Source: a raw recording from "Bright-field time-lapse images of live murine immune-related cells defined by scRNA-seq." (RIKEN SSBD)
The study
The depositors filmed single live mouse cells in bright field, then isolated each with an automated cell picker and profiled it by single-cell RNA sequencing to assign its type. One set covers three cell lines (T cell, leukemia, hematopoietic progenitor); the other covers primary blood CD4+ T, CD8+ T and B cells.

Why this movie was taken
It is one of many recordings in a collection pairing live-cell images with sequencing-defined types, and was not chosen for a particular event. It shows one cell assigned to the leukemia line; the file name suggests the three lines were imaged as a mixture. Greyscale transmitted light, one focal plane, Nikon Ti2-E, 20x objective. Brightness is optical contrast and depends on focus; there is no fluorescent reporter. 30 frames, 1 min apart, 0 to 29 min. The field is 32 x 32 µm, enlarged 4x to 400 x 400 px (0.08 µm per pixel), with fixed contrast. The crop appears re-centred on the cell in each frame, so travel across the dish cannot be read. No treatment or stimulus is recorded; medium, temperature and substrate are unknown.

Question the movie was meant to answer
What do the shape, outline and internal texture of this cell look like over 29 min, and do they change?

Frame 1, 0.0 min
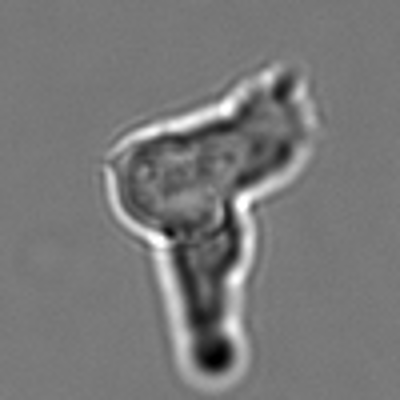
This is a single mouse cell assigned to the leukemia line, and its shape depends on a thin actomyosin cortex beneath the plasma membrane. In leukocytes generally, branched actin polymerisation pushes out broad, flat protrusions, while myosin II contracts the cortex and pulls in the rear, often as a narrow tail called a uropod. Microtubules and membrane-cortex linkers help keep the two ends distinct. With no stimulus recorded, the movie asks how much this cell remodels itself unprompted over 29 min, before sequencing assigns its type.

At the start the cell is already strongly polarised rather than round. A body about 10 µm across extends a broad, irregular-edged lobe on one side and, at an angle to it, a tapering stalk roughly as long as the body that ends in a dense, rounded knob. The lobe looks like an actin-driven leading edge and the stalk like a uropod, but one frame cannot show which way either is moving. The knob could also be an adhesion point, a bleb or attached debris. The mottled body probably holds the nucleus, whose margin may be the curved line at the stalk's base, with granules or vesicles around it. The continuous outline and structured interior suggest an intact cell.

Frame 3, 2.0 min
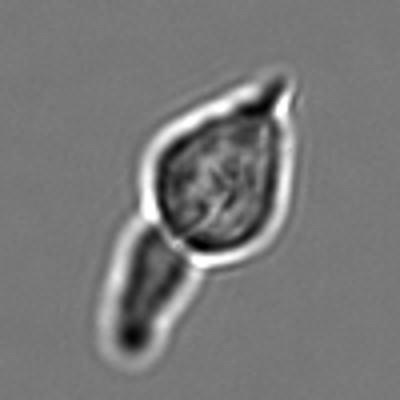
The cell runs through a fast cycle of stretching and retraction. By 1 min the bent body has straightened into a column at least 29 µm long, with mottled cytoplasm reaching down into the stalk. By 2 min that cytoplasm has gathered into a compact teardrop about 11 µm wide, leaving the stalk smoother and the broad lobe reduced to a short, dense point at the far end. Actin-driven extension followed by myosin II contraction of the cortex would fit this speed, with pressure moving the contents into the body. The stalk and its knob persist throughout, so they are more stable than the lobe, as a uropod would be. A firmly anchored tether is less likely: judged against the fixed background pattern, the tail tip itself moves about 7 µm in the first minute, in the direction of the front, while the body's centre moves about 10 µm.

A sharp line now separates body and stalk, probably the rounded body's edge overlying a thinner stalk, or a tight cortical constriction. The similar line at 0 min may therefore have been this edge rather than the nuclear margin. The continuous column at 1 min argues against two separate cells.

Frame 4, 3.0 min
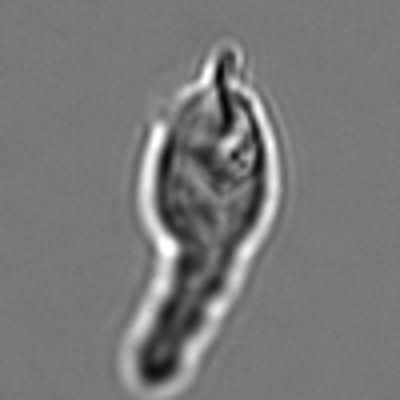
The cell is stretching again, and its body and stalk have reopened into one continuous space. The sharp boundary between them is gone. The body, narrowed to about 10 µm, now funnels smoothly into the stalk, and overall length has risen from roughly 25 to 27 µm. This confirms that the boundary was temporary, as expected if a cortical constriction relaxed or an overlapping body edge straightened out. Cytoplasm has probably moved back into the stalk, whose smooth interior has become uneven and whose sides look beaded. The knob is broader and less compact, which suits a deformable part of the cell better than attached debris.

At the opposite end, the short point has become a narrow projection continuous with a dense ridge across the body, probably a membrane fold or ruffle. Beside it the outline has faded along one shoulder, perhaps where a thin protrusion is starting, though a focus change could also do this. The V-shaped line inside might be a nuclear margin or another fold.

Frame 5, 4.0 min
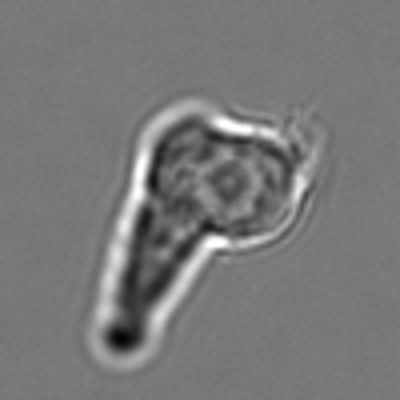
The cell shortens again and turns its front to a new side. It contracts from about 27 to 22 µm, excluding faint protrusions, and the narrow projection and dense ridge disappear, so that ridge was a temporary fold or ruffle. The shortening comes from the old front falling back: the front end moves about 8-10 µm toward the tail, while the tail tip is not drawn up but itself slips back by about 4-5 µm. The body now bulges sideways, meeting the stalk at a sharp notch on one flank while the other flank stays nearly straight. Thin, frayed projections at the bulge's outer corner are probably new actin-driven ruffles or fine spikes. Cortical contraction pushing cytoplasm sideways, with actin polymerisation choosing a new front, would explain this, though a one-minute gap hides the order. The whole cell's backward slip suggests that it is held only loosely.

The stalk has become a smooth cone, its beading gone, and the knob is compact and dense again. Its reversible shape change further supports a cell part under changing tension, as at a uropod. Inside the bulge, a rounded, ring-like structure about 5 µm across may be the nucleus with a nucleolus, although a vacuole or focus could look similar.

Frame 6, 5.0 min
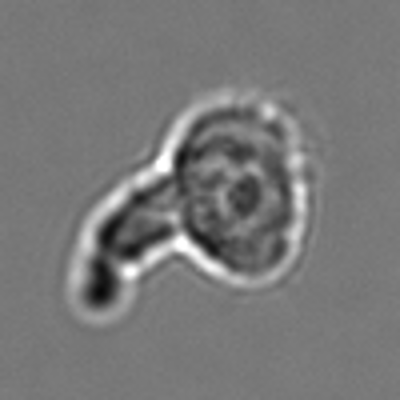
The cell has completed the turn it began a minute ago, with its contents swept into a broad, rounded front and the stalk swung behind it. The body has spread to about 15 µm across the new axis, and the frayed projections have given way to a finely scalloped outer edge. Ruffling has probably spread along this margin, though a focus shift could soften it too. The new front has not yet carried the cell forward: the whole cell slides about 11 µm in this minute, sideways and toward its tail.

The stalk is shorter and kinked: its base lines up with the new front while the knob, now elongated, keeps roughly the old direction. The tip therefore lags the turn, as a trailing uropod would. It also moves about 7 µm across the dish, which argues against a firm adhesion there. Notches on both flanks now mark a neck, and the boundary line has returned across it as the granular cytoplasm withdrew from the stalk. Its return on contraction fits a reversible cortical constriction, or again an overlapping body edge.

The ring-like structure persists with a darker, roughly 3 µm core, making a nucleolus within the nucleus more plausible.

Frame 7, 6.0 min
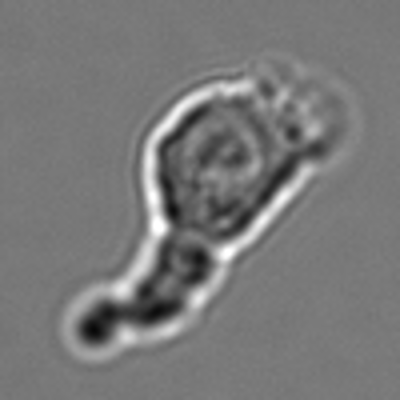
The cell has pushed out a thin new sheet, and the body narrows behind it. The scalloped margin opens into a faint fan about 9 µm wide and several micrometres deep, with dense spots along its base. A lamellipodium-like sheet built by branched actin polymerisation fits best, with the spots perhaps ruffles or folds; a blister-like bleb is less likely given the thin, irregular fan. Body width falls from about 15 to 11 µm while overall length rises from about 22 to 28 µm, probably because front protrusion couples with cortical squeezing along the flanks. The backward slide has reversed: the sheet's edge advances about 9 µm while the tail tip follows by only 3-4 µm, so the front outruns the rear.

The stalk has swung into line with the body, and the knob now bends the opposite way, so it can pivot and was not simply keeping an old direction. The neck persists despite stretching, which weakens the earlier link between this boundary and contraction. Rounded structures have appeared in the stalk, probably vesicles or membrane folds. The single dark core has given way to several patches within a larger oval outline, making the nucleolus reading less secure, though focus or nuclear rotation could explain it.

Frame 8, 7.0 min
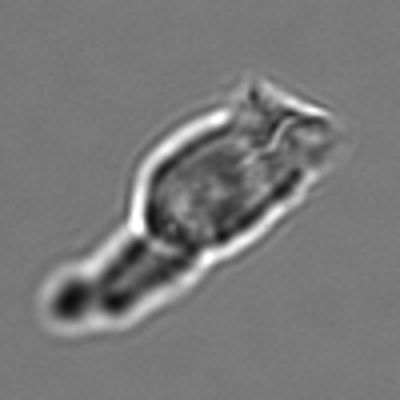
The front sheet is being reworked into folds while the cell stays stretched. Much of the faint fan has given way to a straight, sharp margin about 6 µm long between two corners, with a wavy crease running back from it toward the body. The lamellipodium-like sheet has probably lifted or buckled into ruffles, as happens when protrusion outruns adhesion, although tension between two attached corners could also straighten the edge. Its folding favours a thin sheet over a bleb.

The body narrows further, to about 9-10 µm, while overall length changes little. The stalk loses its kink and lines up with the body, as it would if pulled taut between front and rear. Its rounded structures are gone, leaving a pale lengthwise strip, so they were more likely folds of the bent stalk than lasting vesicles. The knob is now set off by a pale gap, but the continuous outline argues against detachment.

The neck line persists through this second stretched frame, further weakening its link to shortening. The nuclear oval is no longer distinct, so the nucleus's position remains uncertain.

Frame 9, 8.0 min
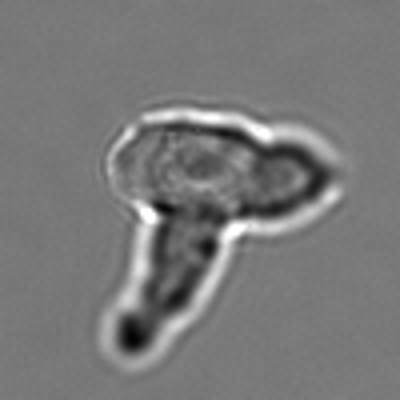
The cell abandons its long, single-front shape and spreads sideways into a T. Overall length falls from about 28 to 21 µm, while the body widens to about 18-19 µm across the stalk. The folded sheet and its crease are gone. Two unlike lobes lie on either side: one broad, with a thin outline and faint arcs inside, and one thick-edged and pointed, set off by a shallow waist. The pointed lobe lies on the side of the old front, and its outline fades at the very tip, so it may be that front drawn in but still protruding. The broad lobe may be a flatter rival front, or simply a flank swollen by displaced cytoplasm. Which will lead cannot be read from this frame. Cortical contraction would help push cytoplasm outward.

The notches on both flanks remain, but the line across the neck has vanished as the cell shortened, which argues against my earlier link between that line and contraction. The knob's pale gap has closed, confirming that it had not detached. A ring around a dark core has reappeared above the stalk's base, again favouring a nucleus with a nucleolus, and its earlier disappearance was probably due to focus or rotation.

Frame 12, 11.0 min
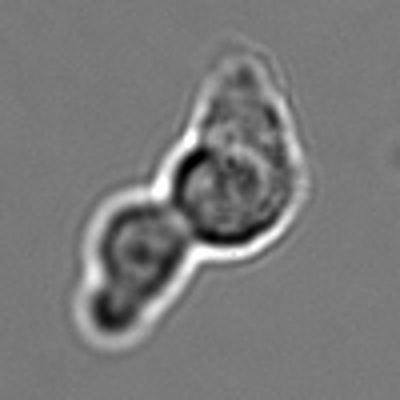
The cell resolves its two-front contest and squeezes its contents forward. By 9 min the pointed lobe has sprouted a faint, ruffled sheet, while the broad lobe has thickened at its edge and curled back beside the stalk. The pointed lobe has won, and the broad one is withdrawing. By 10 min the loser has merged into the body, whose contents bulge into a shortened stalk behind a shallow waist. Body and tail travel together toward the winning front, about 14 µm in three minutes.

By 11 min the order has flipped. A rounded body about 10-11 µm wide, with a granular, tapering front, now lies ahead of a tight neck, and a smaller bulge carrying the knob trails behind. The dark patches that probably mark the nucleus have moved ahead with it. Rear myosin II contraction probably drove this flow through a cortical constriction; in T cells crossing endothelium, myosin IIA gathers at the rear and around the nucleus and is needed to bring the nucleus through the gap [PMC3777879]. Here no outside barrier is visible, and a new neck could have formed instead. The continuous outline at 10 min and the lack of mitotic rounding argue against division.

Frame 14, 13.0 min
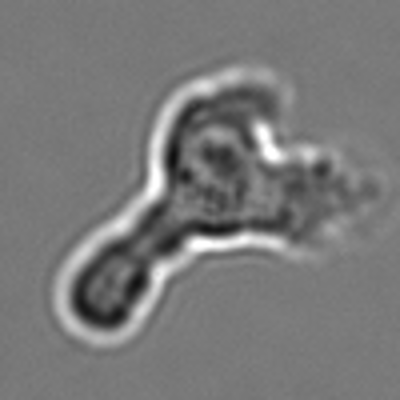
The cell opens its tight neck and then turns, starting a new front on one flank. By 12 min the two bulges rejoin as a bent column, which further weakens division and shows that the 11 min constriction was temporary. The tapering front has become blunt, with only a faint sheet ahead of it, and the cell has almost stopped, moving less than 1 µm. By 13 min a ragged, granular fan about 8-9 µm wide has emerged at roughly a right angle to it, probably an actin-driven lamellipodium with ruffles. The old front remains as a smooth, thick-edged lobe across a sharp notch, so it has probably stalled, as in the earlier two-front contest. The new fan is not yet pulling the cell along, because body and tail together slip about 6 µm backward in the same minute.

The ring-and-dark-core structure stays in the body ahead of the neck, consistent with a nucleus that has not yet followed the turn. Behind it the tail narrows again into a thin waist and a rounded bulb, as rear myosin II contraction could produce. The knob has blended into this bulb, so it is deformable cell material rather than the lasting, distinct structure I first suggested.

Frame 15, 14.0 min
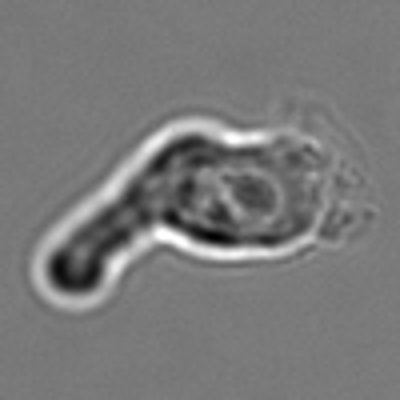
The cell continues its turn by swinging its body behind the new flank front. The stalled old front has been drawn in, leaving only a low shoulder on the body, so the new front dominates for now. The granular fan has become a very thin sheet about 12 µm wide, with small dense spots and a fine line separating it from the thicker body. This fits an actin-driven lamellipodium spreading ahead of the cytoplasm, with the spots perhaps ruffles or adhesions.

The ring-and-dark-core structure, now a crisp oval about 5 µm across, lies directly behind the sheet. The probable nucleus has therefore swung round with the body, following the new front, though sharper focus helps define it.

Behind it, the waist has widened and the bulb shrunk into a mottled stalk with a dense tip, as if rear contraction pushed contents forward. The tail tip also advances about 4 µm, slightly more than the body. That tip resembles the earlier knob, so the knob is probably a recurring state of the contracted tail end rather than a feature that was lost.

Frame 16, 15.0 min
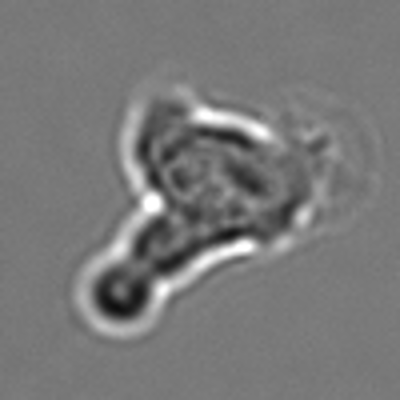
The cell carries two fronts at once again, keeping the new sheet while a second lobe grows. The low shoulder left by the old front has grown into a blunt lobe with a faint, open tip; actin assembly there was probably suppressed only briefly. In neutrophils, one protrusion raises membrane tension and so restrains others [PMC4900667], and a similar but incomplete restraint could act here. The established sheet still reaches about 4-5 µm ahead, now with a smoother, arc-like rim. Most of its dense spots have given way to one small fold, favouring short-lived ruffles over stable adhesions.

Excluding the sheet, the cell shortens from about 23 to 20 µm, and contents fill a broad wedge at the base of the stalk. The rear is not being drawn up to an anchored front: front and tail both move backward, by about 8-10 and 6-7 µm, so the sheet is not holding the cell in place. The sharp notch has moved to the opposite flank beneath the new lobe, as bending between body and tail would produce. The knob is rounder and more pinched off, which fits local cortical contraction.

The crisp oval has dissolved into separate dark patches within a larger, indistinct outline. They could be nucleoli in a nucleus bigger than that 5 µm ring, but focus or rotation could also explain this.

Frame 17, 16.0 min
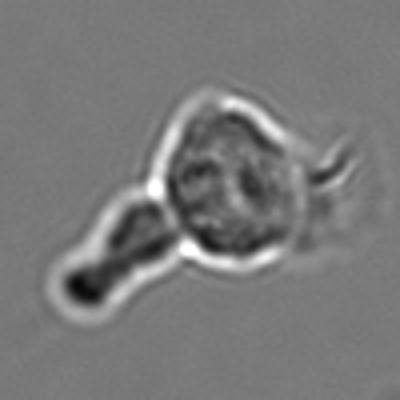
The cell gathers its contents into a rounded body ahead of a re-formed neck and drops its second front again. The granular wedge that filled the stalk's base has emptied or been drawn forward, leaving a body about 11 by 13 µm. Notches on both flanks mark a neck roughly 5 µm wide, with a curved boundary across it. Rear cortical contraction pushing cytoplasm forward would fit, although the body's edge rounding up over a thinner stalk could draw the same line.

The side lobe has lost its faint, open tip and shrunk to a smooth corner, as if cortical tension overcame actin assembly there. The established sheet persists, but its small fold has become a curved ridge about 4 µm long, probably a ruffle, while its rim is harder to see.

The knob has lost its pinch and merged with a straighter stalk, so local constriction has relaxed at the tip while the neck tightened. Two dark patches remain inside the body, consistent with nucleoli in a large nucleus, but no nuclear margin is clear.

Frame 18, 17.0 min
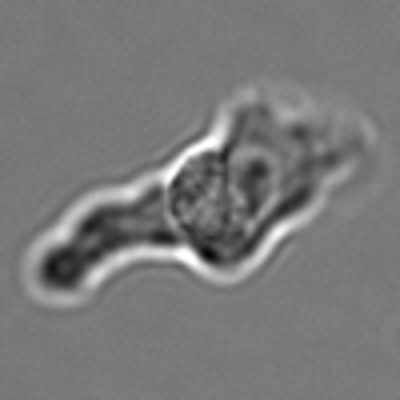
The cell moves from gathering its contents to spreading them into the front, and stretches again. Granular cytoplasm fills the base of the former thin sheet, so the thicker cell body lengthens from about 21 to 25 µm. The curved ridge has been absorbed into a broad, uneven front about 11 µm wide. Its faint, scalloped margin now includes the corner that had gone smooth, so actin assembly has probably resumed there, merging both sites into one front instead of one winning.

The stalk lengthens slightly and curves. The front is not pulling ahead of a held tail, because the whole cell slips about 5 µm sideways and backward; the tail tip slips back about 5 µm and the front only about 2 µm, which stretches the cell between them. The notches at the neck become shallower, yet the curved line across it stays crisp. That weakens tight constriction as its cause and makes the rear edge of the nucleus plausible again. The finely granular region ahead of it, with the oval and dark core reappearing alongside, could be one large, folded nucleus about 8-9 µm across. However, it could equally be granule-rich cytoplasm behind a smaller nucleus, with the fine line between the two regions a membrane fold.

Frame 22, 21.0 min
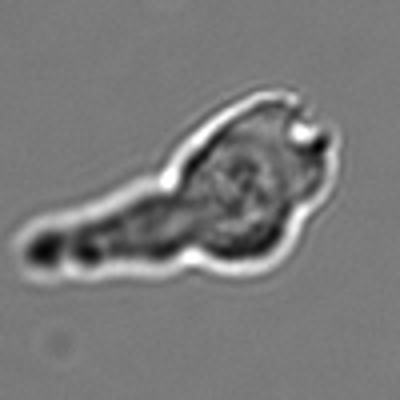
The cell gives up its broad front, squeezes and stretches, and makes its fastest run forward so far. The front I described as merged at 17 min was short-lived. By 18 min it has shrunk to a small ruffle on a smooth spindle, and by 19 min to a single point ahead of a rounded body and re-formed neck. By 20 min the cell is a column about 30 µm long ending in three thin projections, perhaps actin-bundled spikes or folds of a collapsing sheet. Between 18 and 20 min body and tail move together about 25 µm, front first, at 11-14 µm per minute. This is at the fast end for leukocyte crawling and needs no wide lamellipodium, although the medium may have carried a loosely held cell. By 21 min the run has stopped and the front has fallen back 3-4 µm over a nearly stationary tail, leaving the cell shorter and wider, with a blunt front split by a cleft where membrane has probably folded or retracted between two lobes.

The tail tip bends and beads into two dense knobs, as local cortical contraction or membrane folding could produce. The line across the neck is gone at 18 and 21 min, even though notches are present at 21, so my reading of it as the rear nuclear edge is weaker; an overlapping body edge fits better. The dark patches stay in the body, but their pattern keeps changing, so nuclear shape remains uncertain.

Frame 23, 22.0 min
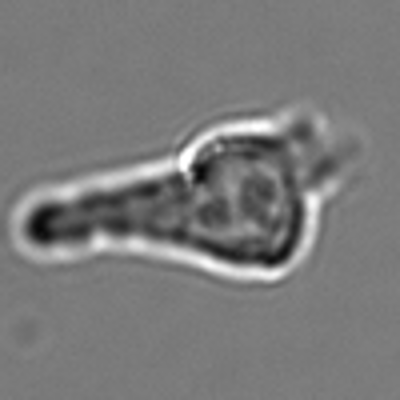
The cell draws up its rear and restarts protrusion at one corner of the front. The cleft between the two blunt lobes is gone. A faint, ragged fringe, about 7 µm wide and reaching 4-5 µm, now extends beyond a smooth body edge, while the thick part shortens from about 26 to 23 µm. The thick front edge stays almost in place and the tail tip advances about 3 µm, so the shortening comes from the rear moving up, as myosin II contraction behind a held front would produce. New actin assembly in a thin, ruffled sheet best fits the fringe, although collapsing lobes that leave folded membrane behind could look similar. Two dense streaks in the fringe may be remnants of those lobes.

The tail's two knobs have merged into one rounded cap on a straighter stalk. The gap between them was therefore a reversible pinch or fold, not a fragment being shed.

One flank notch has smoothed out. The other has deepened into a short inward crease that does not cross the neck, as bending or membrane overlap would produce, rather than a ring-like constriction. Ahead of it, two dark patches about 2-3 µm across sit in paler material, again consistent with nucleoli in one large nucleus, though its margin remains unclear.

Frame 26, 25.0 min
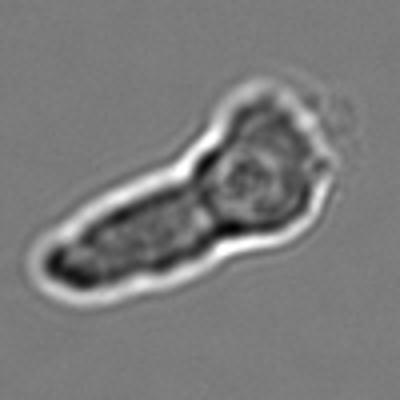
The cell moves steadily forward while contents spread back along its stalk, then re-forms a neck and broadens its front. Body and tail travel together at about 5-6 µm per minute, roughly 16 µm in all, so the tail is carried along rather than anchored. By 23 min the flank crease has opened, confirming that it was temporary, and mottled cytoplasm runs into the stalk. By 24 min the cell is a column about 27 µm long, with a stalk widened from about 5-6 to 8 µm. A notch marks a new waist, and by 25 min a line crosses it, with both flanks pinched. A cortical constriction would explain this, though body overlap could add to the line. The stalk stays granular and full, so any squeeze has not yet emptied it forward.

The ragged fringe shrinks, leaving a faint veil and small spots. Meanwhile the thick front spreads from about 8 to 13 µm and bulges to one side, probably as pressure fills a new lobe. Directly ahead of the neck, the ring and dark core return, about 5 µm across, consistent with a nucleus held in front of the constriction.

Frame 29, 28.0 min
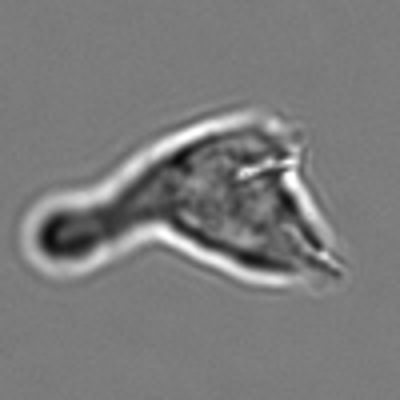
The cell completes the forward squeeze that had only begun at 25 min, then stops and uses the filled body to build a new wide front. By 26 min the granular stalk has become smooth and narrower, about 8 to 6 µm, behind a rounded body roughly 11 µm wide. The squeeze accompanies a last forward step of about 7 µm by body and tail together. Rear myosin II contraction driving cytoplasm through the neck would fit. A thin, smooth rim borders the front, then by 27 min a jagged projection replaces it, probably actin-driven ruffling. From 26 to 28 min the tail tip moves only about 1 µm per minute or less, so this ruffling reshapes the front without carrying the cell forward.

By 28 min the body has splayed into a wedge, with a straight margin about 10 µm long ending in a pointed corner. A sharp ridge runs 4-5 µm back across the body, as at 7 min, probably a sheet folding back or buckling under tension. The neck opens into a funnel and its line disappears, while the bent tail pinches into a rounded bulb, so constriction has apparently shifted rearward.

At 27 min a ring about 7-8 µm across favours a nucleus larger than the earlier 5 µm ring, but it blurs again by 28 min.

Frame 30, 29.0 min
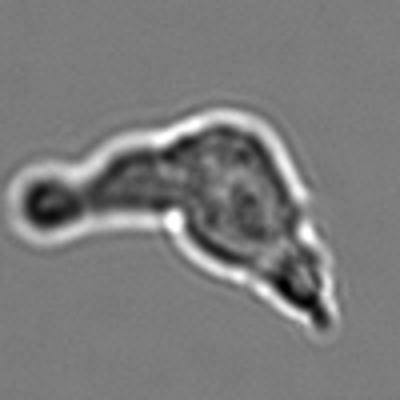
The cell drops its wide front and bends, drawing protrusion into a single corner. The straight margin and sharp ridge are gone within a minute, so that ridge was another short-lived fold. One front corner has withdrawn into a smooth shoulder, as cortical tension overcoming actin assembly would produce, while the other has become a dense, tapering point, either an advancing tip or the crumpled remains of the sheet. The tail bulb shifts less than 1 µm while the body's centre swings nearly 3 µm to the side of that point, so the cell now pivots about its rear.

The stalk just ahead of the tail bulb has swollen by about 1 µm and looks mottled, so contents have probably moved back into it. The bulb remains about as pinched as before, so the rearward constriction has held. A sharp notch has returned at the neck on one flank only, which favours bending over a contractile ring. An oval with a dark core is again visible ahead of it, consistent with a nucleus.

Over 29 min, the cell keeps reshaping its front and neck yet never loses its body-tail polarity, rounds up or divides. It also travels, ending about 70 µm from its place at 5 min, although the frames cannot show how much of this is crawling and how much is drift.

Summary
In leukocytes generally, actin polymerisation extends the front while myosin II contracts the cortex and rear; no molecule is labelled here, so these assignments are inferred. This leukemia-line cell kept a wide body and narrow tail throughout but rebuilt its front repeatedly. It stretched to a column by 1 min, shortened by 2 min and turned by 5 min. Thin, lamellipodium-like sheets appeared at 6, 9-10, 13-17 and 22 min, and some folded or shrank within minutes. Lobes competed at 8-10 and 13-16 min; a side front faded at 14, returned at 15 and receded again at 16 min. Contents gathered ahead of a neck at 2, 11, 16, 19 and 26 min, then the neck reopened or the cell stretched, as rear contraction and relaxation would produce. The tail alternated between smooth, beaded and knobbed forms. The cell also moved, as read from the fixed background behind the re-centred crop: it slid backward at 3-5 min, went forward about 29 µm by 11 min, fell back about 16 µm by 17 min, ran forward about 52 µm by 26 min (fastest at 18-20 min, 11-14 µm per minute), then nearly stopped. By 29 min it was bent, with one pointed front corner and a pinched tail bulb. It neither rounded up nor divided.

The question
The cell is elongated and strongly polarised, with a broad, variable front, a mottled body and a tapering tail. All three requested features change. Overall shape moves between column (1, 20 min), T (8 min), wedge (28 min) and bent form (29 min). The outline changes from scalloped (5 min) to fan-edged (6, 13 min), cleft (21 min) and pointed (29 min). The texture always includes patches, with an intermittent ring and dark core (such as 4-5, 8, 13-14, 25 min). The movie answers clearly for shape and outline, but only partly for texture, because focus or rotation could alter it. Adhesion and molecular causes cannot be read. One cell cannot define the leukemia type: of three other recordings of this line, one cell was polarised with a tail knob, and two stayed round and still.

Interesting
1. The tail axis swung roughly 90° between 0 and 29 min, with back-swings of up to about 30°, while body-tail polarity persisted. A fixed tail pivot is excluded for most of the movie, because the tail tip itself travelled with the body; only at 26-29 min did it stay within about 1-2 µm while the body swung. The cell may therefore steer by moving its front and dragging its rear. I am confident of the rotation, but not of the cause. Wider-field imaging with adhesion reporters would test it.

2. Front activity and travel did not always match. The cell moved tail-first by 6-8 µm in single minutes (such as 12-13 and 14-15 min) while sheets were out, yet made its fastest run with a narrow front. The other polarised leukemia cell moved front-first in 27 of 29 minutes, so loose adhesion, passive drift or a moved dish could explain this one's reversals. I am confident of the displacement if the stage held, as recordings of still cells suggest, and unsure of the mechanism. Beads in the medium and on the dish would separate crawling from drift.

3. The probable nucleus repeatedly lay ahead of the neck (11, 16, 25 min). Rear contraction may push it forward, as myosin IIA helps to do in T cells crossing endothelium [PMC3777879], although the neck line may be body overlap. My confidence is moderate for position and low for mechanism. A DNA dye, a myosin II reporter and blebbistatin would test it.

4. The tail beaded and merged reversibly (21-22 min), suggesting local cortical tension rather than fragment shedding. I am fairly confident that it is reversible, but not of its cause. Faster imaging with membrane and actin reporters could separate pinching from folding.

